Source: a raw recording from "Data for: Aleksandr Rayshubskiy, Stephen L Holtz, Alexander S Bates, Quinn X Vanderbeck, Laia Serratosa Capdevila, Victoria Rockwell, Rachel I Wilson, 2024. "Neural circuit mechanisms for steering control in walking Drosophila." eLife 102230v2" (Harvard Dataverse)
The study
The deposit holds volumetric two-photon recordings of the central complex in living Drosophila, inferred to be tethered on a ball: 177 trials from four experimental and four control flies. Labels suggest GCaMP6f in E-PG compass neurons (60D05) and the ATP-gated channel P2X2 in P-EN1 neurons; controls seem to lack the P-EN1 driver. All this is inferred.

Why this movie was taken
It is one routine trial of the experimental group, not chosen for its content. Top: green is channel 1 (inferred GCaMP6f, gamma 0.8), magenta the red detector (source unknown). Bottom: green dF/F of the same field, black-red-yellow-white for 0 to 1.7; F is each pixel's 20th percentile, with the divisor floored in dim areas. 250 frames, 0.2421 s each, 0 to 60.5 s. Pulses inferred to be pump puffs (presumably ATP; dose and site unrecorded) at 2.0, 17.5, 30.0 and 42.2 s. Each frame averages 3 volumes of 16 planes (nominal 5 µm step), so depths overlap. Smoothed, not motion corrected: brain movement can change dF/F. Neuropil unnamed (possibly ellipsoid body, oblique); orientation and scale unknown. Walking not shown.

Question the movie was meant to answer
Does the green signal change over the trial, where, and with what timing relative to the logged pulses, if any?

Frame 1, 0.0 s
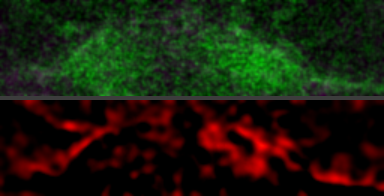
The E-PG compass neurons, which appear to carry the GCaMP6f, hold the fly's sense of heading. From other work, their dendrites tile the ellipsoid body as wedges, and recurrent excitation with broad inhibition confines activity to one bump whose position follows heading. E-PGs excite P-EN neurons in the protocerebral bridge; P-ENs also carry turning signals and project back to the ellipsoid body, shifted by roughly one wedge. When P-ENs on one side are more active, they push the bump round the ring. P2X2, probably expressed in P-EN1, would let puffed ATP depolarise these cells without a turn, testing whether the compass can be driven through them.

Two seconds before the first logged pulse, the E-PG population is already unevenly active, as expected of a spontaneously running compass. Two GCaMP lobes flank a dimmer centre, perhaps opposite sides of an obliquely viewed ellipsoid body. One lobe is brighter and also holds a broad cluster of moderately raised dF/F, so calcium there is probably above its own baseline, not just better labelled. This may be the bump, though one noisy frame cannot establish it. Narrow raised bands along the other lobe's border and a thin lateral process could equally reflect brain movement.

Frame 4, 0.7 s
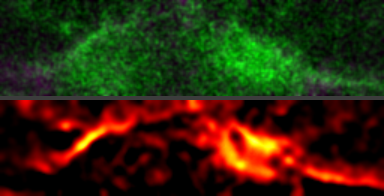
The E-PG neurons of the already brighter lobe become more active over 0.7 s, which strengthens the case that the compass bump lies there. Their dF/F climbs at each step, from patchy and moderate to about 1 in the strongest parts, and raw GCaMP brightens too. The other lobe's interior stays low or dims slightly, so this is not a uniform rise in excitation or brightness. Recurrent excitation with broad inhibition would produce this contrast, though inhibition itself is not measured. The peak builds in place rather than travelling between lobes, so there is no clear sign of the bump rotating.

The rise precedes the first logged pulse by more than a second, so it is probably spontaneous, perhaps linked to walking or arousal, and sets the variability any ATP effect must exceed. The other lobe's border and the lateral process also strengthen together. Such thin edges suggest that brain movement contributes, although calcium in those neurites remains possible.

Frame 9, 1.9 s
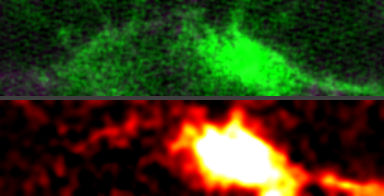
The E-PG neurons in the active lobe become far more active, in two steps. Their dF/F builds until 1.2 s, pauses or dips slightly at 1.5 s, then jumps by 1.7 s, saturating most of the lobe. Raw GCaMP brightens too, so this is probably a large calcium rise. Activity spreads toward the midline, as if neighbouring wedges join or the bump widens, but it does not cross into the other lobe. That lobe is at most slightly dimmer, which would be consistent with stronger broad inhibition.

The jump appears just before the logged 2.0 s pulse, so ATP acting through P2X2 is not its simplest cause; spontaneous activity is. Only the 1.9 s frame could overlap the pulse. A small timing error or smoothing across time could bring the two together, so a drug effect remains possible.

The whole brain sits displaced by about 3% of the structure's width from 0.7 to 1.5 s, then slips most of the way back by 1.7 s. The other lobe's bright border fades with that return, so it was mostly movement, and part of the 1.7 s step may be too. The steady climb before it, and the further rise of lobe and lateral process once the brain is nearly back, more probably report calcium.

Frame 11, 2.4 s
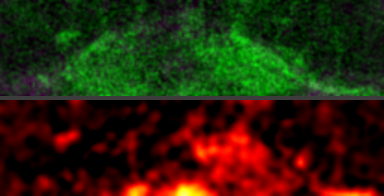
The active E-PG lobe loses its strong calcium signal just after the logged 2.0 s pulse. It weakens slightly by 2.2 s, mainly at its edges, then falls within one frame from saturated dF/F to about 0.5. Raw GCaMP drops too, leaving the lobes more nearly equal. The other lobe's interior dF/F stays low, so the bump has not clearly jumped there.

New calcium appears at the same time along the field's lower margin: a patch near the midline is already rising at 2.2 s and exceeds 1 by 2.4 s, with a weaker one toward the other lobe. If ATP drove P-EN1 cells, they could excite E-PGs at such a site, only partly in view, and broad inhibition would then quench the old bump.

Movement contributes little here. The outline slips by less than 1% of the structure's width between 2.2 and 2.4 s, far too little to empty a broad lobe, although a change of depth is harder to exclude. The fall is faster than the 0.43 s half-decay of GCaMP6f in strongly driven fly motor terminals (PMC4846379), so firing probably stopped almost at once. One event cannot separate drug, pressure and spontaneous causes.

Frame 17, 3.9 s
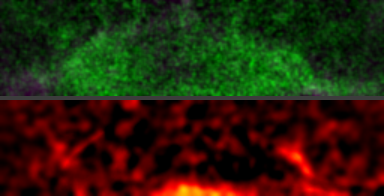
The E-PG compass now looks as if its bump has left the old lobe and a new active site has taken over at the midline. The old lobe's residual calcium falls from about 0.5 dF/F to near baseline by 2.9 s and stays there. Its raw GCaMP outline remains in view, about as bright as the other lobe, so these neurons have probably quietened rather than left the field.

Meanwhile the lower margin forms one midline focus that saturates at 2.7 s, about 0.7 s after the pulse, then weakens but persists to 3.9 s. This strengthens the idea of a relocated bump, with broad inhibition silencing the old one. P-EN1 cells driven by ATP could cause this, but so could a spontaneous turn.

The focus is cut off by the field edge, but tissue sliding into view is a poor explanation. It saturates while the brain is almost in place, and the larger shift comes only at 3.1 to 3.6 s, when it is already waning. Before the pulse the brain sat well toward the opposite margin, exposing tissue beyond this edge, and no focus showed. The streaks after 3.2 s do reflect that movement; the old lobe's outer border flares earlier, at 2.7 to 2.9 s, so calcium there is possible.

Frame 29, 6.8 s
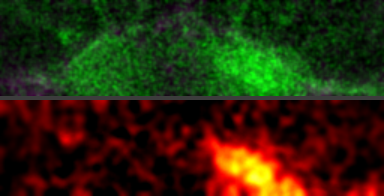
The E-PG compass regains a strong, local bump after a quiet spell, in the lobe joined to the lateral process, the same lobe that held it before the pulse. The midline focus first wanes from 3.9 s and is nearly gone by 5.8 s, so that takeover was temporary. No strong bump is then visible. E-PG activity may simply be weak while the fly is still, although the heading signal can persist in standing flies (PMC9477501), or the bump may lie beyond the cropped field.

A small midline spot returns at 6.3 s; by 6.8 s much of the lobe nears dF/F saturation and its raw GCaMP brightens, while the opposite lobe stays low. This broad interior rise within a stable outline suggests real calcium entry. The thin rims around both lobes at 4.4 s instead coincide with a small whole-brain shift.

Coming nearly 5 s after the pulse, the bump is probably spontaneous or turn-related, though delayed ATP effects remain possible. The lobe fills within one frame of the spot fading and no travelling path is resolved, so a jump and a fast rotation cannot be separated.

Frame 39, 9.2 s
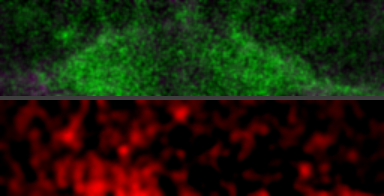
The E-PG bump in the lobe joined to the lateral process surges, collapses and leaves weak activity in the opposite lobe. Its calcium peaks at about 7.3 s, with a saturated dF/F core and bright raw GCaMP, while the opposite lobe stays low, as expected if strong local excitation recruits broad inhibition. The lateral process rises too, with the outline back in place at 7.3 s, so it may carry neurites of the active cells.

dF/F then falls to about 1 by 7.5 s and 0.5 by 8.0 s, a pace that GCaMP6f could follow after firing drops. A small flare at 8.2 to 8.5 s suggests brief re-excitation before near-baseline at 9.2 s. Meanwhile the opposite lobe, not clearly active until now, becomes faintly so at 8.7 s and clearer by 9.2 s, with raw GCaMP brightening.

This handover resembles the bump moving to a new site, but no path across the midline is visible. With no pulse since 2.0 s, ongoing compass activity, perhaps turning, is the likelier cause.

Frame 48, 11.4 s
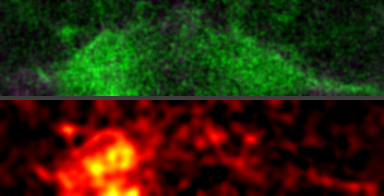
The E-PG compass now holds its bump in the lobe opposite the lateral process, which was low before and after the pulse, so the handover that was only faint at 9.2 s is real. These neurons raise their calcium in bursts: dF/F reaches about 1 near the lower margin at 9.5 s, sags to roughly 0.5 by 10.4 to 10.7 s, then jumps between 11.2 and 11.4 s to above 1 through much of the lobe. Raw GCaMP brightens as well, while the process-side lobe's interior stays low, as broad inhibition would predict.

The activity waxes and wanes in place, so heading may be fairly steady while bump strength varies, perhaps with walking speed or turning, as in other work. No pulse falls here, so ATP is not needed to explain it.

The thin rim along this lobe at 10.2 and 11.2 s coincides with very small brain shifts, but the final rise fills the interior, which favours real calcium entry. A small spot beside the lobe brightens at 9.7 and 11.4 s, possibly a neurite of the active cells.

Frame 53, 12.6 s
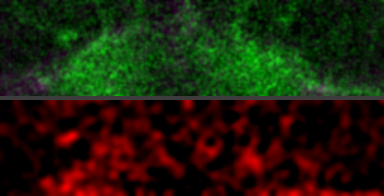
The E-PG bump in the lobe opposite the lateral process fades in place. These neurons' dF/F drops from peaks above 1 to about 0.7 by 11.9 s, then to roughly 0.3 by 12.6 s, and raw GCaMP dims in parallel. This graded decline, halving in roughly half a second, is about what GCaMP6f could follow as firing falls, and the brain hardly moves meanwhile.

The last raised calcium lies toward the lower margin, so the bump may be weakening, perhaps with slower walking, or moving beyond the cropped field. The process-side lobe brightens modestly in raw GCaMP by 12.6 s, with one small raised patch and a thin strip at the field edge. Relief from broad inhibition or an early handover could explain this, but it is close to noise. The small spot beside the fading lobe dims, then returns at 12.6 s, weakening my idea that it belongs to the same active cells. No pulse falls here.

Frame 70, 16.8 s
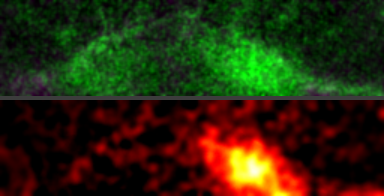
The E-PG compass passes its bump back to the lobe joined to the lateral process, after a last burst and a quiet spell in the other lobe. The fading lobe first re-excites to about 0.6 dF/F at 13.4 s while its partner dims, so the early handover I suggested at 12.6 s had not begun. Its activity then wanes, with the last patch on its midline side, and both lobes are near baseline by 15.3 s.

The new bump appears at about 0.5 by 16.0 s and nears saturation by 16.8 s, with a strong rise in raw GCaMP. A compact core with weaker flanks fits recurrent excitation amplifying a few neighbouring wedges, while the other lobe dims slightly, consistent with broad inhibition. Its filled interior and still outline favour calcium entry over brain movement.

This surge precedes the 17.5 s pulse by about 0.7 s, so it is probably spontaneous or turn-related. It lies in the same lobe that was active just before the first pulse.

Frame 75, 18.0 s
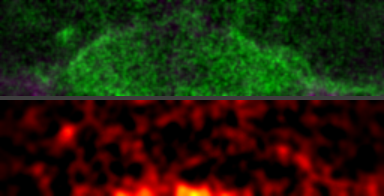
The E-PG compass repeats its response to the first pulse: the existing bump collapses while activity appears at the lower margin, near the midline. The bump was already fading before the 17.5 s pulse, from saturation to about 0.7 dF/F by 17.3 s. It holds there at 17.5 s, drops to about 0.3 by 17.7 s and is near baseline by 18.0 s. Two marginal patches emerge at 17.7 s, within about 0.2 s of the pulse, and the midline one exceeds 1 by 18.0 s.

Both pulses met a bump in the process-side lobe and both were followed by activity at a similar site. That favours a pulse-locked effect: ATP-driven P-EN1 cells could excite E-PGs there, with broad inhibition quenching the old bump. A compass that habitually moves on from this lobe could look similar, although the surge at 6.8 s passed to the opposite lobe without a midline focus.

A puff that displaces the brain could also repeat, but the outline moves by well under 1% of the structure's width while the patches appear, so tissue sliding into view is unlikely. A shift in depth is harder to exclude.

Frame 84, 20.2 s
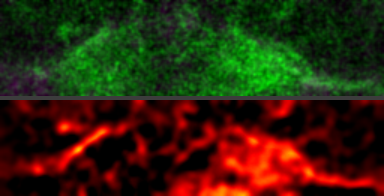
The E-PG compass first builds a strong midline focus, as after the first pulse, then re-establishes its bump in the lobe joined to the lateral process, where it was before this pulse. The focus saturates by 18.2 s, about 0.7 s after the pulse, stays strong at 18.7 s and weakens by 19.0 s. Both lobes' interiors stay low meanwhile, consistent with broad inhibition.

Calcium along the lower margin beneath the process-side lobe is raised from about 18.5 s and strongest at 19.4 to 19.9 s. It reaches the interior by 19.9 s and fills it at roughly 0.7 dF/F by 20.2 s, with brighter raw GCaMP. This could be a bump moving through neighbouring wedges, but the brain shifts from 19.2 to 20.2 s, so the path is uncertain even though the interior rise is broad enough to be real. The repeated focus supports transient ATP drive through P-EN1, with the compass perhaps recovering afterwards.

Displacement is a weak rival for the focus, since the outline is still until 19.0 s. That lobe's outer rim flares with the focus over the same still interval, so it too may be calcium. The opposite rim and lateral process at 20.2 s do coincide with the later shift.

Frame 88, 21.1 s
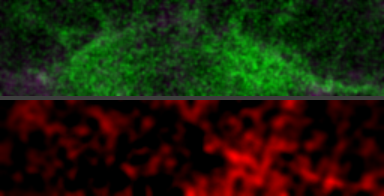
The E-PG bump in the lobe joined to the lateral process weakens without moving. The lobe's interior calcium falls in steps, from roughly 0.7 dF/F to about 0.5 by 20.7 s and 0.3 to 0.4 in patches by 21.1 s, with dimmer raw GCaMP. GCaMP6f could follow this pace as firing drops. The marginal activity toward the midline lasts until 20.4 s, then largely goes by 20.7 s, while the opposite lobe's interior stays low. The bump has therefore not visibly passed there, and weaker drive, perhaps slower walking, is as likely as movement beyond the crop. The lobe is still above baseline at 21.1 s, so the bump has not clearly gone.

The rims of both lobes and the lateral process stay raised until 20.7 s, then mostly fade together by 20.9 s as the brain slips back into place. Part of the 20.2 s peak was therefore probably displacement. The interior signal outlasts most of the rims, which still favours some real E-PG activity, now more than 3 s after the pulse.

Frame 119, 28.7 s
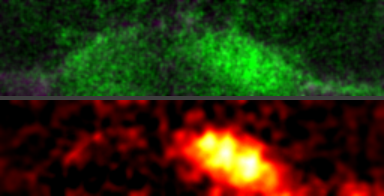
The E-PG compass fires one more burst in the lobe joined to the lateral process, falls quiet for several seconds, then rebuilds a very strong bump in the same lobe. The burst lifts the lobe's core above 1 dF/F at 21.6 s, with raw GCaMP about a third brighter, and is nearly gone by 22.4 s. The outline is still and the last pulse is 4 s past, so this is probably spontaneous calcium entry. As it ends, weak activity appears at the lower margin near the midline and under the opposite lobe, far below the post-pulse foci. Marginal patches at 23.6 to 24.3 s coincide with a whole-brain shift and are probably movement. From 24.8 to 27.5 s both lobes show only flicker, perhaps because the fly is standing still.

Between 27.8 and 28.7 s, calcium rises to near saturation in a sharply bounded band filling much of the lobe's interior. Raw GCaMP brightens strongly while the opposite lobe dims slightly. This fits recurrent excitation amplifying neighbouring wedges, with broad inhibition quieting the others. The stable outline favours real calcium entry over movement.

Again the surge precedes a pulse, here by at least 1.3 s, so it is probably spontaneous or linked to walking.

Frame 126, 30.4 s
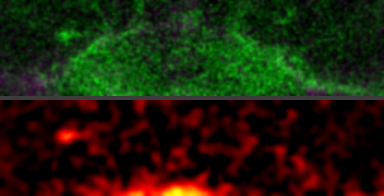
The E-PG compass responds to a third pulse much as before: the old bump goes silent and a midline focus appears at the lower margin. Most of the bump's decline comes first. Its calcium saturates at 28.9 s, drops to about 0.6 dF/F by 29.2 s, rebounds to roughly 0.9 at 29.6 s and is down to about 0.6 by 29.9 s, so the 30.0 s pulse meets a weakening bump. It is about 0.4 at 30.1 s and near baseline by 30.4 s, when the focus, absent one frame earlier, exceeds 1.

Three similar onsets within about half a second of a pulse make coincidence unlikely. Local ATP drive through P-EN1, with broad inhibition quenching the remaining bump, fits. The outline moves by well under 1% of the structure's width as the focus appears, so puff-driven sliding of the tissue is a poor alternative. A spot beside the opposite lobe flares at the same moment, which could be calcium in another neurite or a small change of depth.

The steep drop at 29.2 s, with no pulse and a still outline, shows that such an abrupt loss does not by itself imply a puff effect.

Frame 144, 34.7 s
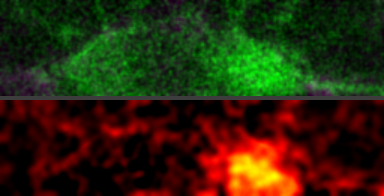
The E-PG compass again forms only a temporary midline focus, then shows weak activity in the lobe opposite the lateral process before a strong bump returns to the lobe it held before the 30.0 s pulse. The focus saturates by 30.6 s and stays strong past 31.1 s. By 31.8 s it has weakened and extended along the lower margin toward the opposite lobe. Activity there dips at 32.3 s, then that lobe's lower part exceeds 1 at 32.8 s and its interior holds diffuse dF/F of about 0.4 at 33.3 s. This could be activity passing through neighbouring wedges, in the other direction from the second pulse, but the dip means the path is not continuous in view. If ATP drives P-EN1, the starting site may be fixed while later turning sets the exit.

That activity fades by 34.0 s. By 34.7 s the lobe joined to the process exceeds 1, with much brighter raw GCaMP, while its partner dims, as broad inhibition predicts. No path is visible, and at 4.7 s after the pulse this is probably spontaneous or turn-related. The thin rim beside the process brightens at 31.1 and 31.8 s although the outline is still, so sideways movement explains neither it nor the focus; calcium in edge neurites is a better guess.

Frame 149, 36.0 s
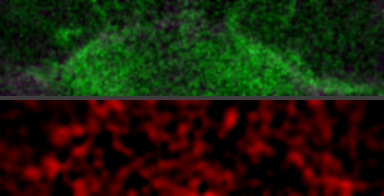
The E-PG compass loses its bump again, this time 5 to 6 s after the last pulse, so this circuit can silence a strong bump within a second without a recent puff. The lobe joined to the lateral process still peaks above 1 dF/F at 35.0 s, though patchier, then falls to about 0.6 by 35.2 s, 0.4 by 35.5 s and near baseline by 35.7 s. Raw GCaMP dims in step, at a pace GCaMP6f could roughly follow if firing nearly stopped.

The opposite lobe's raw GCaMP recovers as its partner fades, consistent with relief from broad inhibition. Its lower margin reaches about 0.6 at 35.7 s but is quiet by 36.0 s, too brief to call a handover. No strong midline focus follows, so bump loss alone does not produce one, which favours a pulse-linked cause, most simply ATP drive.

The opposite rim and lateral process flare together at 35.0 s during a small whole-brain shift, which may contribute to the early patchiness. That shift also produces no midline focus.

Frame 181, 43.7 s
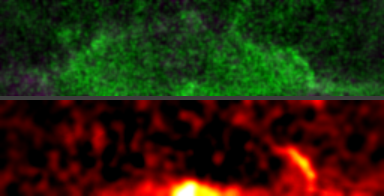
The E-PG compass repeats its post-pulse pattern a fourth time, after a weak handover and another quiet spell. The process-side lobe re-excites weakly at 36.2 to 36.5 s. The opposite lobe gains calcium near its midline side by 37.2 s, then holds diffuse dF/F of about 0.4 at 38.6 s with brighter raw GCaMP. A weak handover therefore did follow the bump loss I described at 36.0 s. Both lobes are quiet by 39.8 s.

A new bump builds in the lobe joined to the process from about 41.3 s, roughly 1 s before the pulse, and peaks above 1 just as the pulse falls, so the puff did not start it. At 42.5 s it is still strong, but the midline focus is already rising. The focus saturates by 42.8 s, with a raw GCaMP spot, and the lobe's interior is near baseline by 43.0 s. This fits ATP drive through P-EN1, with broad inhibition quenching the bump.

That lobe's outer border also brightens while the rest of the outline stays in place to within a few thousandths of its width. Sliding tissue therefore does not explain the focus, and the border may hold active neurites. Rims at 37.2 s, by contrast, accompany a real shift, with no strong midline focus.

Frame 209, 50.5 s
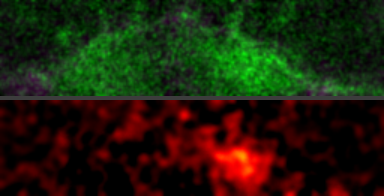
The E-PG compass again loses its midline focus, then shows activity in the lobe opposite the lateral process, before a bump re-forms on the process side. By 44.9 s the focus has dropped from saturation to about 0.5 dF/F and stretches along the lower margin toward the opposite lobe. The margin is nearly quiet at 45.4 s; that lobe's lower part then reaches about 1 at 45.9 s, with brighter raw GCaMP, and is quiet again by 46.6 to 47.1 s. This repeats the exit direction after the third pulse but not the second, so any ATP drive probably sets the focus more reliably than what follows. The quiet gap means that no continuous path is seen, so a bump that slid out of view and one that reappeared at a new site look alike.

The brain shifts sideways at about 47.7 s, by some 3% of the structure's width, and the streaks then are movement. At 49.3 s both lobes are weakly raised, then by 50.3 to 50.5 s the process-side lobe gains a compact interior bump of about 0.8 while its partner dims slightly. This resembles recurrent excitation and broad inhibition selecting one site. At about 8 s after the pulse, it is probably spontaneous or turn-related.

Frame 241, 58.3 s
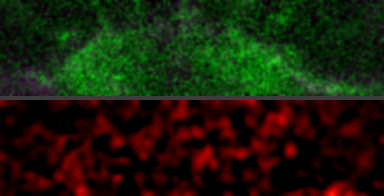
The E-PG compass strengthens its bump in the lobe joined to the lateral process, holds it unevenly for about 3 s, then lets it lapse into another quiet spell. Calcium peaks at roughly 1.4 dF/F around 51.8 s, with the core widening toward the midline as if neighbouring wedges join, while raw GCaMP in the opposite lobe stays low. The lateral process rises too, so it may carry neurites of these cells, though a slight shift could add to this.

The decline is not smooth. The core dips to about 0.6 at 52.2 s and rebounds above 1.5 one frame later, stays near 0.8 to 1 until about 54.2 s, falls to 0.5, flares once more to about 1 at 55.2 s and is near baseline by 55.6 s. Firing therefore seems to come in bursts at one site, perhaps as the fly's drive or walking varies, though small shifts around 52 and 55 s may exaggerate the swings. Weak, diffuse calcium in both lobes at 57.1 s is gone by 58.3 s, and raw GCaMP ends nearly balanced between them.

No pulse falls here, and no midline focus follows the loss. This again ties that focus to the puffs.

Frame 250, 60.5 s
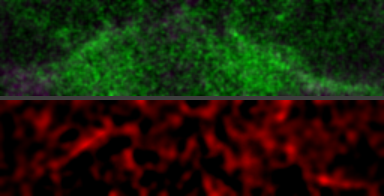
The E-PG compass stays quiet to the end of the trial, with no bump re-forming in view. Both lobes' interiors show only scattered, low dF/F that changes from frame to frame. Raw GCaMP remains in both and is slightly brighter on the process side at 60.5 s, too small a difference to call a new bump. E-PG firing is probably low, perhaps because the fly is standing still, or the bump lies beyond the crop.

The outer rim of the lobe opposite the process flares thinly at 58.8 s, fades by 59.3 s and returns at 60.5 s, both times with the lateral process. Paired edges without interior activity point to slight brain movement. Movement can therefore brighten the process by itself, but over the trial the process also rises with the adjoining lobe's bump while the outline is still, so it may both shift and carry neurites of those cells.

These shifts produce no midline focus. The strong foci remain tied to the four pulses, and larger shifts earlier in the trial did not produce them either. Flies lacking P2X2 in P-EN1 are still needed to show that ATP drive through those cells is the cause.

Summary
E-PG neurons, which appear to carry the GCaMP6f, hold heading as one bump of activity. Other work shows that P-ENs excite E-PGs and that blocking P-EN output weakens the bump (PMC5440168); models add recurrent excitation and broad inhibition.

All four pulses met activity in the same lobe, the one joined to the lateral process; it was waning before the second and third pulses, but peaked at the first and fourth. That activity collapsed and a focus at the lower margin near the midline appeared within about 0.3 s of each pulse, saturated within about 0.7 s and faded over seconds. The outer rim beside the process brightened with it. Bumps also surged in the process-side lobe without a recent pulse (6.8–7.3, 21.6, 34.7, 50–55 s), the opposite lobe was active at 9–14 s, and the compass was quiet around 25–27 s and after 58 s. The opposite lobe dimmed by only a few percent during surges, so inhibition is inferred, not shown.

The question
Largely answered for timing, not for cause. GCaMP clearly changes within the lobes and at the lower margin near the midline. Lobe surges and losses occur with and without pulses, so most are probably spontaneous or turn-related. The strong midline focus followed all four pulses and occurred at no other time; a much weaker midline spot appeared at 6.3 s.

In-plane movement is a poor explanation. After the last three pulses the outline stayed within about 1 pixel while the focus formed, and larger shifts at 0.7–1.5, 24 and 47.7 s made none. Depth changes are not excluded. In another experimental fly, all 12 pulses checked across three trials were followed within about half a second by a bump at one fixed site in full view, with shifts of at most 2 pixels. A control fly without the P-EN1 driver showed no such response to seven puffs, and an unpulsed trial of this fly showed no focus, but compass activity was weak in both. ATP drive through P-EN1 is therefore the best explanation, pending more active controls.

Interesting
1. The process-side bump peaked within about 1.2 s of every logged pulse, at or before it. Shifting the pulse times around this trial rarely reproduces this (about 1 in 80), which suggests that puffs were timed to the fly's state, but several pulses in the other fly came without a strong preceding bump. Confidence is moderate for the pattern and low for its cause. Check the pump trigger against bump position and walking.

2. Recovery differed although the focus recurred. Activity next appeared under the process-side lobe at 19.4 s, partly confounded by movement, but toward the opposite lobe by 31.8 and 44.9 s, with brief quiet gaps. The puff may set the starting site, with turning choosing the exit. Confidence is low. Image the whole ring, relating exit direction to turning.

3. Both lobes went quiet for seconds, then strong bumps returned. Walking or arousal may set bump strength, or the bump may leave the crop. Confidence is high for the quiet in view and low for its cause. Image the whole ring with ball tracking.

